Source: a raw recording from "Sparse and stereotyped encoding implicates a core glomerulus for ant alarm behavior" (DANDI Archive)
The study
The authors image odour-evoked calcium in the antennal lobe, the brain's first smell centre, of living clonal raider ants (Ooceraea biroi). They give alarm pheromones, general odorants or paraffin oil (negative control) to ask how alarm pheromones are represented across glomeruli and how alike this is between individuals.

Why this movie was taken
It is one of many recordings, from the unilateral alarm pheromone set; it was not chosen for what it shows. The ant is a female worker 97-104 days into adulthood (ObirOrco-QF2, 15xQUAS-GCaMP6s, ie1-DsRed). GCaMP6s in olfactory sensory neuron axons brightens as calcium rises. The alarm pheromone 4-methyl-3-hexanol (48%) is given from 2.3 to 7.3 s. Right antennal lobe, two-photon; up lateral, right anterior, but the picture may be rotated or mirrored. Left panel: fluorescence, dim planes brightened. Right panel: rise over the first two volumes, largest among planes, black 0% or less to white +281%; falls are not shown. Both project 8 of 33 planes (35-140 µm deep, 15 µm apart), so depth is lost. Sideways movement was corrected, bleaching was not; movement or depth drift can cause speckle, patches or bright edges. 40 volumes, about 1.2 s apart, 0-47.18 s; 0.385 µm per pixel.

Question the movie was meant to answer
Does calcium in the sensory axons change around the odour, and if so where, when and for how long?

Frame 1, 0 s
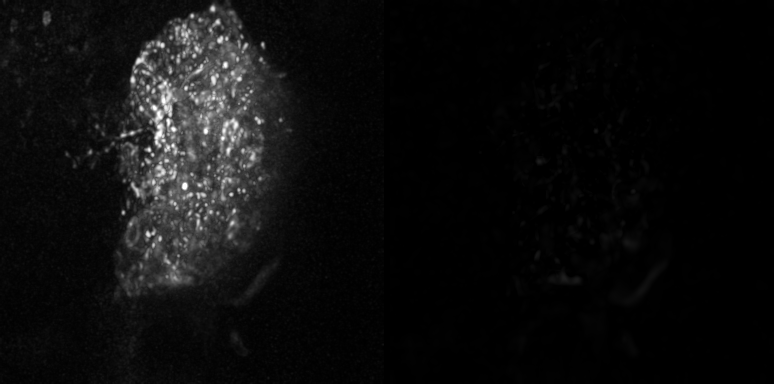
The sensory axons of the antennal lobe are at rest, about two seconds before the ant receives an alarm pheromone. Olfactory sensory neurons in the antenna send axons into this lobe, where axons of neurons sharing an odorant receptor generally converge on one glomerulus, a ball of synaptic neuropil; clonal raider ants are known to have about 500. When an odour opens the receptor–Orco channels, the neurons fire and calcium enters their terminals, driving transmitter release onto projection neurons and local interneurons. Because Orco drives GCaMP6s here, the signal is sensory input rather than the lobe's output.

Resting GCaMP6s already outlines the lobe as crowded bright puncta, probably axon varicosities or terminals, among fainter rounded or ring-like profiles that probably mark glomeruli. Resting brightness mixes sensor amount with calcium, and overlapping planes hide glomerular borders, so bright spots need not be active axons. The rise panel is nearly black, with only faint scattered flecks, but this volume is part of its own baseline, so that shows little more than a starting level.

The test is whether 4-methyl-3-hexanol recruits a few glomeruli or many, and whether their calcium outlasts the five-second pulse.

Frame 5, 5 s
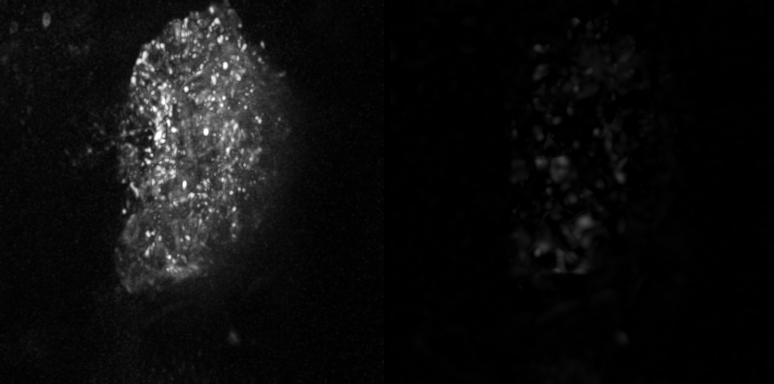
About 2.5 seconds into the alarm pheromone pulse, the sensory axons show no odour response that can be separated from tissue movement. Faint rises near the end of the lobe that is probably medial appear around odour onset and strengthen slightly. By 5 s, modest rises are scattered through much of the lobe, some of them rounded and about the size of a small glomerulus.

Those patches could be terminals filling with calcium as 4-methyl-3-hexanol opens receptor–Orco channels. However, the lobe also seems to shift in depth in this last volume: new bright puncta appear, a ring-like profile blurs and the beaded axon-like processes beside the lobe fade. An elongated structure outside the lobe also fades and partly returns, which sensory firing would not explain.

GCaMP6s usually reports strong firing within about a second, so a strongly driven glomerulus should already fill in as one compact, persistent patch. None clearly does, though weak recruitment remains possible.

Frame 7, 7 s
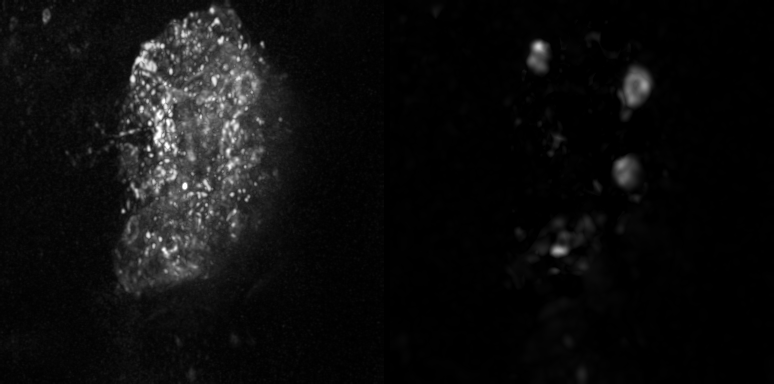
The alarm pheromone is now driving a small set of glomeruli: calcium rises in discrete, compact patches while most of the lobe stays near baseline. The first fills at 6 s near the probably lateral end and persists at 7 s. Two more, along the opposite, probably anterior side, are only faint at 6 s and strong by 7 s. One rises as a ring that also appears in the GCaMP6s fluorescence. In several insects sensory axons end mainly in a glomerulus's outer rind, which could explain this shape.

Most likely, neurons sharing a sensitive receptor fire together and load their terminals with calcium. The stagger may reflect odour arrival, receptor sensitivity or the sequential scanning of planes. A patchy cluster near the medial end is less certain, since small rises were already there.

The scattered 5 s rises have mostly vanished and the beaded processes are back, supporting transient movement. My expectation of a clear response by 5 s was too early: recruitment becomes obvious about four seconds after nominal onset.

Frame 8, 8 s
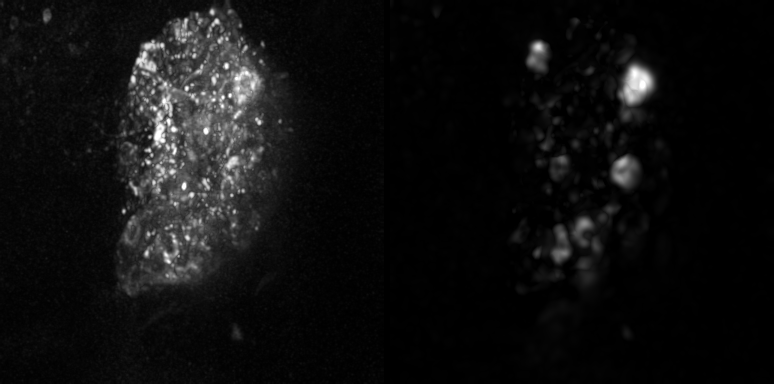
The most strongly driven glomerulus is still gaining calcium around the nominal end of the pulse. The anterior glomerulus that rose as a ring at 7 s is now much brighter and filled across its centre, and it stands out in the GCaMP6s fluorescence too. Its anterior partner also climbs, by about 40%, to roughly double its resting signal, while the first-recruited lateral glomerulus is close to a plateau. The three inputs thus differ in strength and time course, probably because their receptors differ in sensitivity to 4-methyl-3-hexanol. Odour lingering in the air stream and GCaMP6s's slow decay could both carry the rise past 7.3 s.

The filled centre may mean that weaker core terminals have joined in, or that another depth has come into view, so the rind explanation is less secure.

The lobe has probably shifted again: the beaded processes fade and faint flecks return, as at 5 s. A weak mid-lobe ring comes up with them, as it did at 5 s, so displacement explains it better than recruitment. The reshaped medial cluster, now including a C-shaped patch, is well above its 5 s level and could be further recruited glomeruli, but it needs to persist.

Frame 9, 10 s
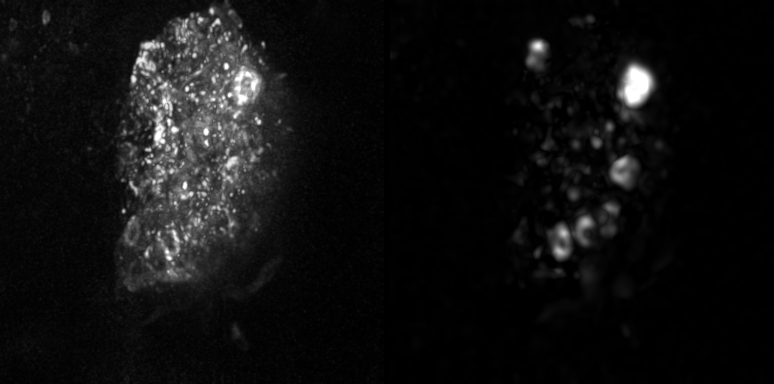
The strongest anterior glomerulus is still gaining calcium about two seconds after the nominal end of the pulse, saturating the rise panel. Slow GCaMP6s decay could prolong a signal but not easily increase it, so the sensory neurons are probably still firing, because odour arrived late or lingers. The other anterior glomerulus and the lateral one hold roughly steady.

Recruitment now looks broader: near the medial end, the C-shaped patch persists and strengthens, and its neighbour resolves into a ring. These are probably two further responding glomeruli, with a weaker clump beside them still uncertain. The weak mid-lobe ring has largely faded, so it was probably movement or a very brief input.

In GCaMP6s fluorescence, the strongest glomerulus again has a bright rim and dimmer core, although its proportional rise spans both. Sensory terminals may be denser in the rind but active throughout, so the filled centre at 8 s does not rule out the rind explanation.

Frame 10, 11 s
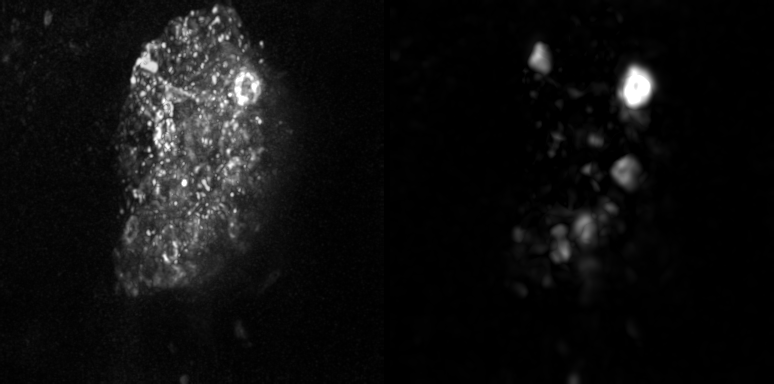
The response has stopped spreading and is holding in the same few glomeruli, nearly four seconds after the nominal end of the pulse. The strongest anterior glomerulus still saturates the rise panel, so further gain would be hidden, but its centre now dips slightly, matching the sharp rim and dim core in GCaMP6s fluorescence. This favours sensory terminals concentrated in the rind, without proving it.

The other anterior glomerulus dims by about a sixth. The lateral one goes from two lobes to a single patch with a lower peak, although it now stands out in fluorescence. At the medial end, the C-shaped patch fills in while its neighbouring ring dims and breaks up.

These dips and reshapings probably reflect depth drift more than changed firing: a thin, branching process, possibly an axon bundle, appears across the lateral lobe at the same time, and many small flecks rearrange. Medial dimming could be early decay, but the persistence elsewhere suggests lingering odour, continued firing or slow calcium clearance.

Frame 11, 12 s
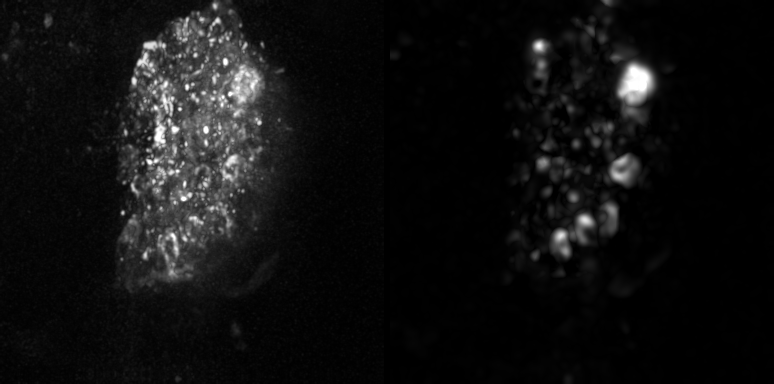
The odour response persists about five seconds after the nominal end of the pulse, but the lobe has probably shifted in depth again, so most changes here say little about firing. The strongest anterior glomerulus still saturates much of the rise panel. In GCaMP6s fluorescence its sharp ring becomes a diffuse, granular patch, and the branching process across the lateral lobe disappears. A shell of sensory terminals would look like a ring when cut through its middle and filled when cut near its cap, so this fits the rind idea.

Small round rises reappear through the lobe, as at 5 and 8 s. They are probably resting bright varicosities moving into view rather than newly recruited glomeruli. Recurrent body movement could cause this, though that is a guess.

The other anterior glomerulus keeps its place, with a clearer rim. The medial pair brightens, and a crescent appears beside it, either new recruitment or a newly exposed edge. The lateral glomerulus breaks into a few beads, so decay and displacement cannot yet be separated there.

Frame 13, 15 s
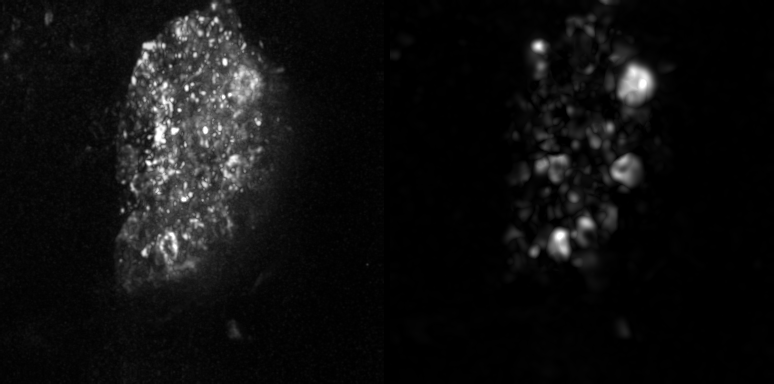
The most strongly driven glomerulus has begun to lose calcium, about six to seven seconds after the nominal end of the pulse. This anterior glomerulus drops once, at 13 s, from broad saturation to one small saturated spot, then holds at roughly 230% above baseline through 15 s, keeping its outline and granular GCaMP6s texture. The resting varicosities keep nearly the same arrangement from 12 to 15 s, so the lobe is holding almost still and the drop probably reflects declining receptor drive plus calcium clearance, blurred by slow sensor decay.

The other anterior glomerulus barely changes, and the lateral one remains a bright bead. The most medial patch brightens slightly while its neighbour and the crescent dim. Bleaching would not produce this mixture, but a small local displacement could, so two volumes cannot show whether input lasts longer in some receptor types than in others.

A mid-lobe ring strengthens across these volumes. It is probably the ring that came up weakly with the flecks at 5 and 8 s and sank with them at 7 and 11 s. In two other trials of this ant the same ring is already bright at odour onset, one of them with isopropanol. It is therefore most likely resting neuropil moved into view, not a slow input.

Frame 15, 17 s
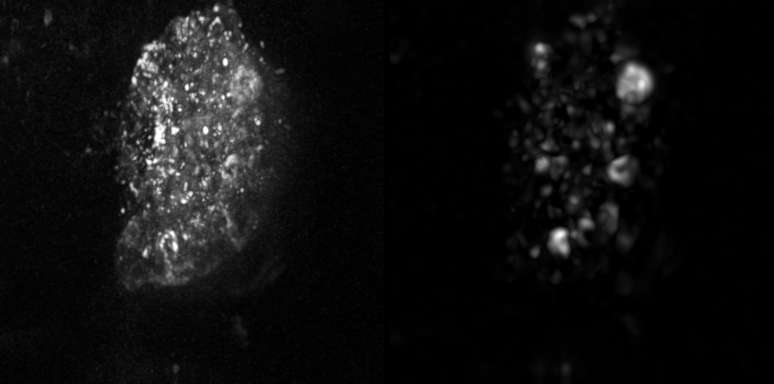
Calcium is now draining from several of the responding glomeruli, about nine to ten seconds after the nominal end of the pulse. The strongest anterior glomerulus dims over both volumes while keeping its outline, and its last bright spot shrinks and falls below saturation. This stable shape, in a lobe that still shows the view it has had since 12 s, supports true decay, as fewer receptor–Orco channels open and the terminals clear calcium, with GCaMP6s probably slowing the visible fall.

The other anterior glomerulus, nearly steady until now, also loses signal and opens into a broken ring around a dim centre. The lateral bead weakens too. The mid-lobe ring fades, but as it behaves like resting neuropil moving through the sampled planes, this does not report the end of an input.

The medial pair is harder to read: the neighbour brightens as the most medial patch dims, then both reverse. Such quick trading suggests slight displacement, and the lobe's medial border sharpens in fluorescence, although the most medial patch clearly remains elevated.

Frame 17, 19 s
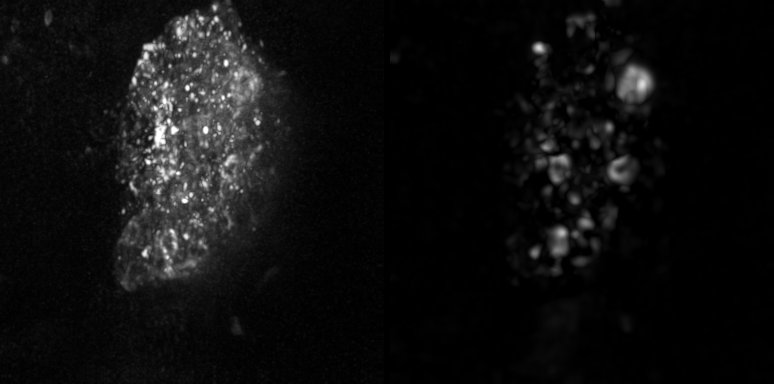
The strongest glomerulus is losing calcium more slowly, and remains clearly elevated about twelve seconds after the nominal end of the pulse. It dims only slightly over these two volumes, to roughly 165% above baseline, with the same outline and the same off-centre bright spot. Its anterior partner also holds as a broken ring. Since 12 s the partner has lost about two-fifths of its rise and the strongest at least that much, saturation having hidden its peak, so their decays look alike. A fall that slows fits declining firing, with residual odour, slow calcium clearance and GCaMP6s unbinding probably sustaining the tail.

The lobe has kept almost the same view since 12 s, which makes this decline credible, but small displacements still shape the weaker sites. The mid-lobe ring jumps up in the last volume while the bead beside it falls, as expected of a structure moving through the sampled planes.

The lateral bead brightens as its neighbour fades, the most medial patch dims and changes shape, and the elongated structure outside the lobe briefly reappears. None of these shows renewed recruitment.

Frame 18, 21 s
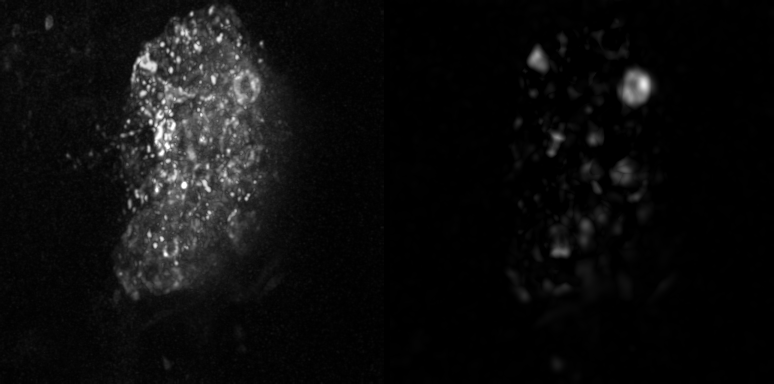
The lobe has moved again, to a view closest to the one just before the odour acted, and this allows a fairer test: the strongest glomerulus remains clearly elevated about 14 seconds after the nominal end of the pulse. Its site is still about twice as bright in GCaMP6s fluorescence as at 2–4 s. Its sharp ring and the branching process across the lateral lobe have returned, as at 11 s, and the beaded processes are clear again. At 11 s this glomerulus saturated the rise panel; now only its off-centre spot is near white, around a dim core. It has therefore lost calcium, although the two views differ somewhat in depth. The ring's return also strengthens the view that sensory terminals are concentrated in the rind.

The lateral bead is again a broad patch that stands out in GCaMP6s fluorescence, so its earlier break-up was probably displacement, and its input has also left a lasting rise. The anterior partner and the most medial patch dim and fragment, mixing decay with movement.

The mid-lobe ring nearly vanishes along with most scattered flecks. This is expected when the lobe returns close to its baseline view, and it further favours displacement over a slow input there.

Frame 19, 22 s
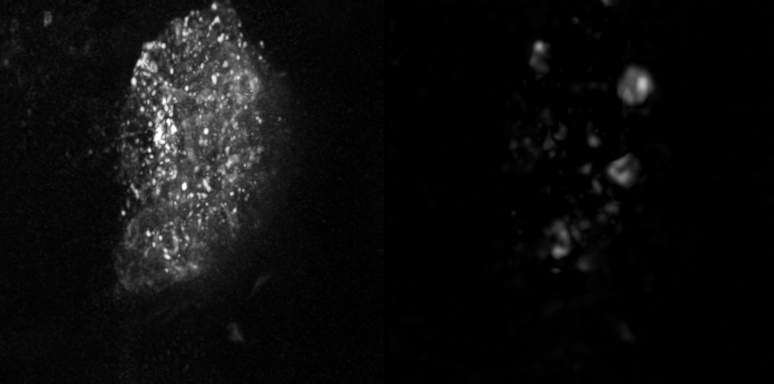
The lobe has probably shifted once more, away from the pre-odour-like view of 21 s, so this volume does not cleanly extend that comparison. In GCaMP6s fluorescence, the strongest glomerulus loses its sharp ring, the branching process across the lateral lobe weakens and the beaded processes fade. That glomerulus also dims in the rise panel but keeps its outline and off-centre spot, so it is still elevated, by roughly 135%, about 15 seconds after the nominal end of the pulse; one step taken during a shift cannot be assigned to calcium clearance alone.

The anterior partner returns as a brighter broken ring, much as at 17–19 s, so its dimming and fragmentation at 21 s were mostly displacement rather than the decay I partly credited. The medial patch likewise regains a curved, rim-like form, and the lateral patch shrinks to a bead with a weak tail. Simultaneous gains and losses without a new stimulus argue against renewed firing. These recurring sites probably retain residual calcium from the odour response.

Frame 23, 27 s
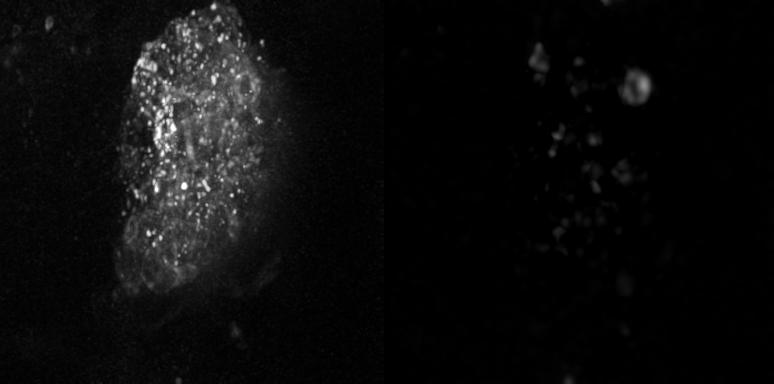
Residual calcium is slowly draining from the responding sensory terminals, and the strongest glomerulus is still elevated about 20 seconds after the nominal end of the pulse. The lobe moves to and fro in depth, but some views recur, so like can now be compared with like. In the ring-and-branch views, this glomerulus dims gradually while keeping its off-centre spot: from about 170% above baseline at 21 s to 150% at 23 s, 120% at 24 s and 90% at 27 s. The 24 and 27 s views also resemble the 11 s one best, when it was saturated. In the view shared by 22 and 25 s it falls from about 135% to 110%.

The anterior partner roughly halves within matched views, and the lateral patch also fades. Real decay therefore underlies the flicker, probably from declining input and calcium clearance. Fluorescence elsewhere in the lobe is down by only about a seventh, so bleaching can add to this fall but not explain it. The medial site is nearly gone by 27 s but reshapes too much to time its recovery.

The strongest glomerulus looks ring-like in one position and filled in the other, which supports a terminal-rich rind.

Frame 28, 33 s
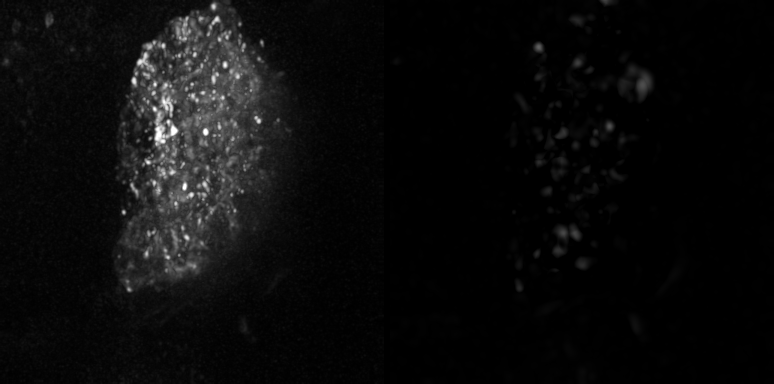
The strongest glomerulus is still giving up calcium, but remains elevated about 25 seconds after the nominal end of the pulse. At 29 s the lobe shows nearly the same view as at 22 and 25 s, and this glomerulus has fallen from about 135% and 110% above baseline to a little under 80%, a fair measure of decay. It then dims at 30 s as its sharp GCaMP6s ring disappears, a step that mixes decay with displacement. From 31 to 33 s it holds near 50%, though broken around a dim gap, as its terminals probably keep only a slowly clearing remnant, with some bleaching possible.

The anterior partner shrinks from a patch to a crescent and is almost lost among flecks by 33 s. The lateral patch is reduced to a bead, though it changes with position as before.

The rises at the medial margin are probably not new recruitment: at 29–31 s they include a flat band matching a streak newly visible in GCaMP6s fluorescence, and a bright varicosity appears mid-lobe at 31 s. The views after 29 s differ again, so slower depth drift probably accompanies the shifts.

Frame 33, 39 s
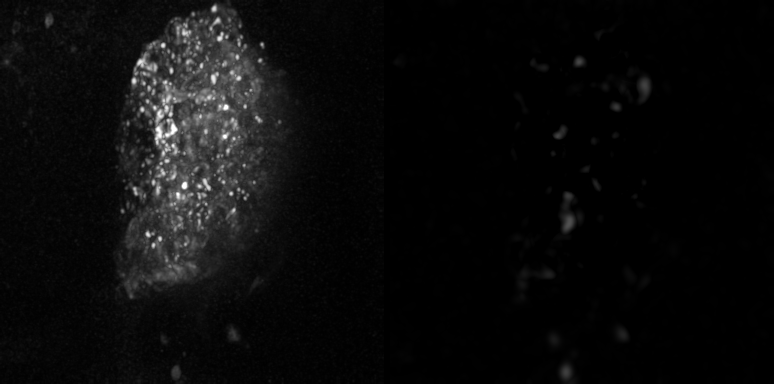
The strongest glomerulus is down to a last crescent of residual calcium, still visible about 32 seconds after the nominal end of the pulse. It becomes a more compact patch with a slightly brighter peak at 34 s, so the gap at 33 s owed something to displacement. By 38–39 s the branching process has returned across the lateral lobe and a faint ring is visible again, in a view closest to that of 29 s. There only the rim beside the old off-centre spot stays elevated, and the site's rise has fallen from a little under 80% to about 25%. With the 22 and 25 s views, this amounts to roughly a halving every seven seconds, perhaps a little slower once bleaching is allowed for.

The anterior partner no longer shows any rise, and the lateral and medial glomeruli cannot be told reliably from scattered flecks. A burst of rises across the lobe and its medial end at 36 s has mostly gone by 38 s, as expected of movement rather than renewed firing. A patch between the mid-lobe and the medial end appears at 38 s and persists at 39 s, but structures outside the lobe also come and go, so newly exposed terminals are likelier than late recruitment.

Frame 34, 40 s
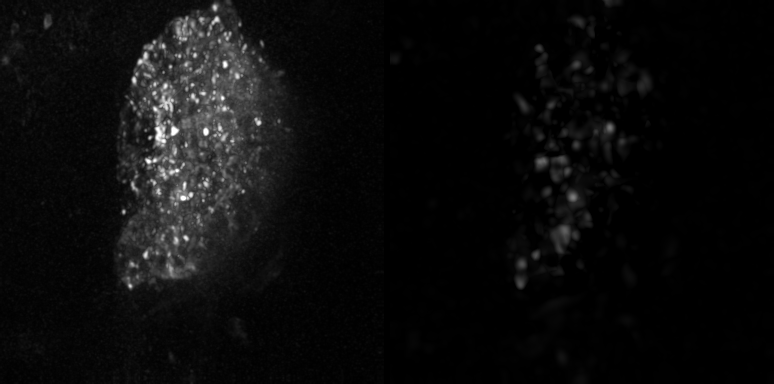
The lobe has shifted in depth again, back to nearly the view it held at 12–19 s, so the many small rises that return across it are not evidence of renewed sensory firing. They appear within one volume, more than 30 seconds after the nominal end of the pulse, as bright varicosities rearrange in GCaMP6s fluorescence and structures outside the lobe fade. Many are the same mid-lobe flecks seen at 12–19 s, including a small spot about as bright now as then, and that makes spontaneous firing a poor explanation.

The return gives a fair test of the odour response. The strongest glomerulus changes from a compact crescent to a fainter, broader patch about 25% above baseline, against some 230% in this view at 13–15 s, so it has lost about nine-tenths of its rise. Its anterior partner, which had doubled its signal, shows none. Neighbouring patches are now about as bright, so the last remnant cannot be assigned to calcium with confidence.

The patch of 38–39 s does not hold together: its main part largely vanishes while a small spot brightens near its other end. That further favours newly exposed terminals over late recruitment of a glomerulus.

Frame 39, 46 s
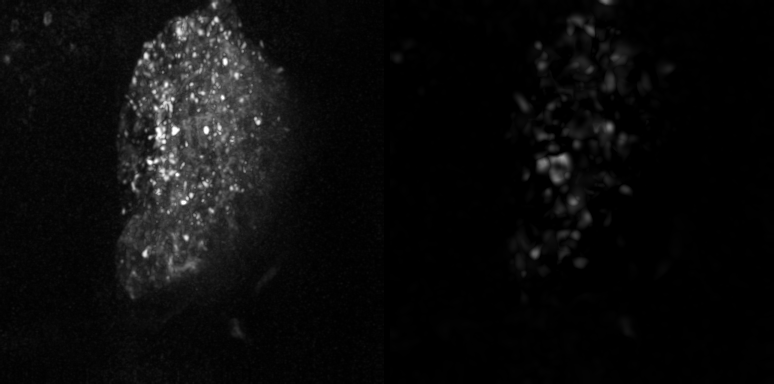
The odour response has nearly gone. The lobe stays close to the view it held at 12–19 s, so the two periods can be compared. The strongest glomerulus's site fades to a dim, broken outline about 15% above baseline, no brighter than its neighbours, against roughly 165–230% there at 13–19 s. Its anterior partner, then still clearly raised, shows no rise at all, and the medial pair keeps only about a fifth of its earlier signal. These terminals have cleared nearly all of their odour-evoked calcium; bleaching of about a fifth across the lobe could hide a small remainder.

A mid-lobe ring and the bead beside it, faint at 40 s, brighten at 41 s and stay through 46 s. Persistence was my test for recruitment at 8 s, but it is not enough: both are about as bright now as at 12–19 s, whereas every responding glomerulus has faded, and both also appear in trials with isopropanol. They are most likely terminal-rich neuropil displaced from its baseline view. A medial patch that fades, returns at 45 s as a structure appears outside the lobe, then fades again is also displacement.

The movie thus supports sparse recruitment from about 6 s, with a slow decline visible until about 39 s.

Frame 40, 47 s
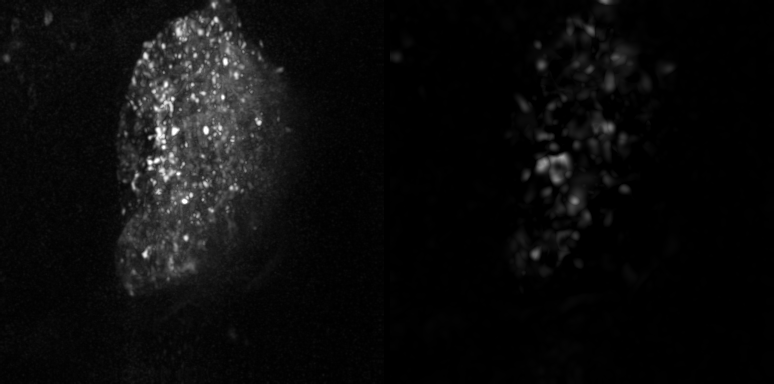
The sensory axons show no new change that can be read as firing, and the recording ends almost 40 seconds after the nominal end of the pulse with the lobe nearly as it was at 46 s. The mid-lobe ring and its neighbouring bead keep their shape and brightness. Such a flat plateau, in a view like that of 12–19 s when both were equally bright, fits terminal-rich neuropil held at a shifted depth. Small medial patches reshape while the elongated structure outside the lobe fades again, so slight displacement continues.

The strongest glomerulus still cannot be separated from the scattered flecks around it. Its terminals have lost at least nine-tenths of the rise they showed in this view at 12–19 s, but the shifted depth and uncorrected bleaching prevent an exact endpoint. The best-supported answer remains sparse input: a few glomeruli recruited from about 6 s, strongest around 10–12 s, then declining over tens of seconds. In work on this species only a small fraction of the roughly 500 glomeruli responds to alarm pheromones [PMC11265976]. This single trial cannot by itself show which of these sites belong to the reproducible representation.

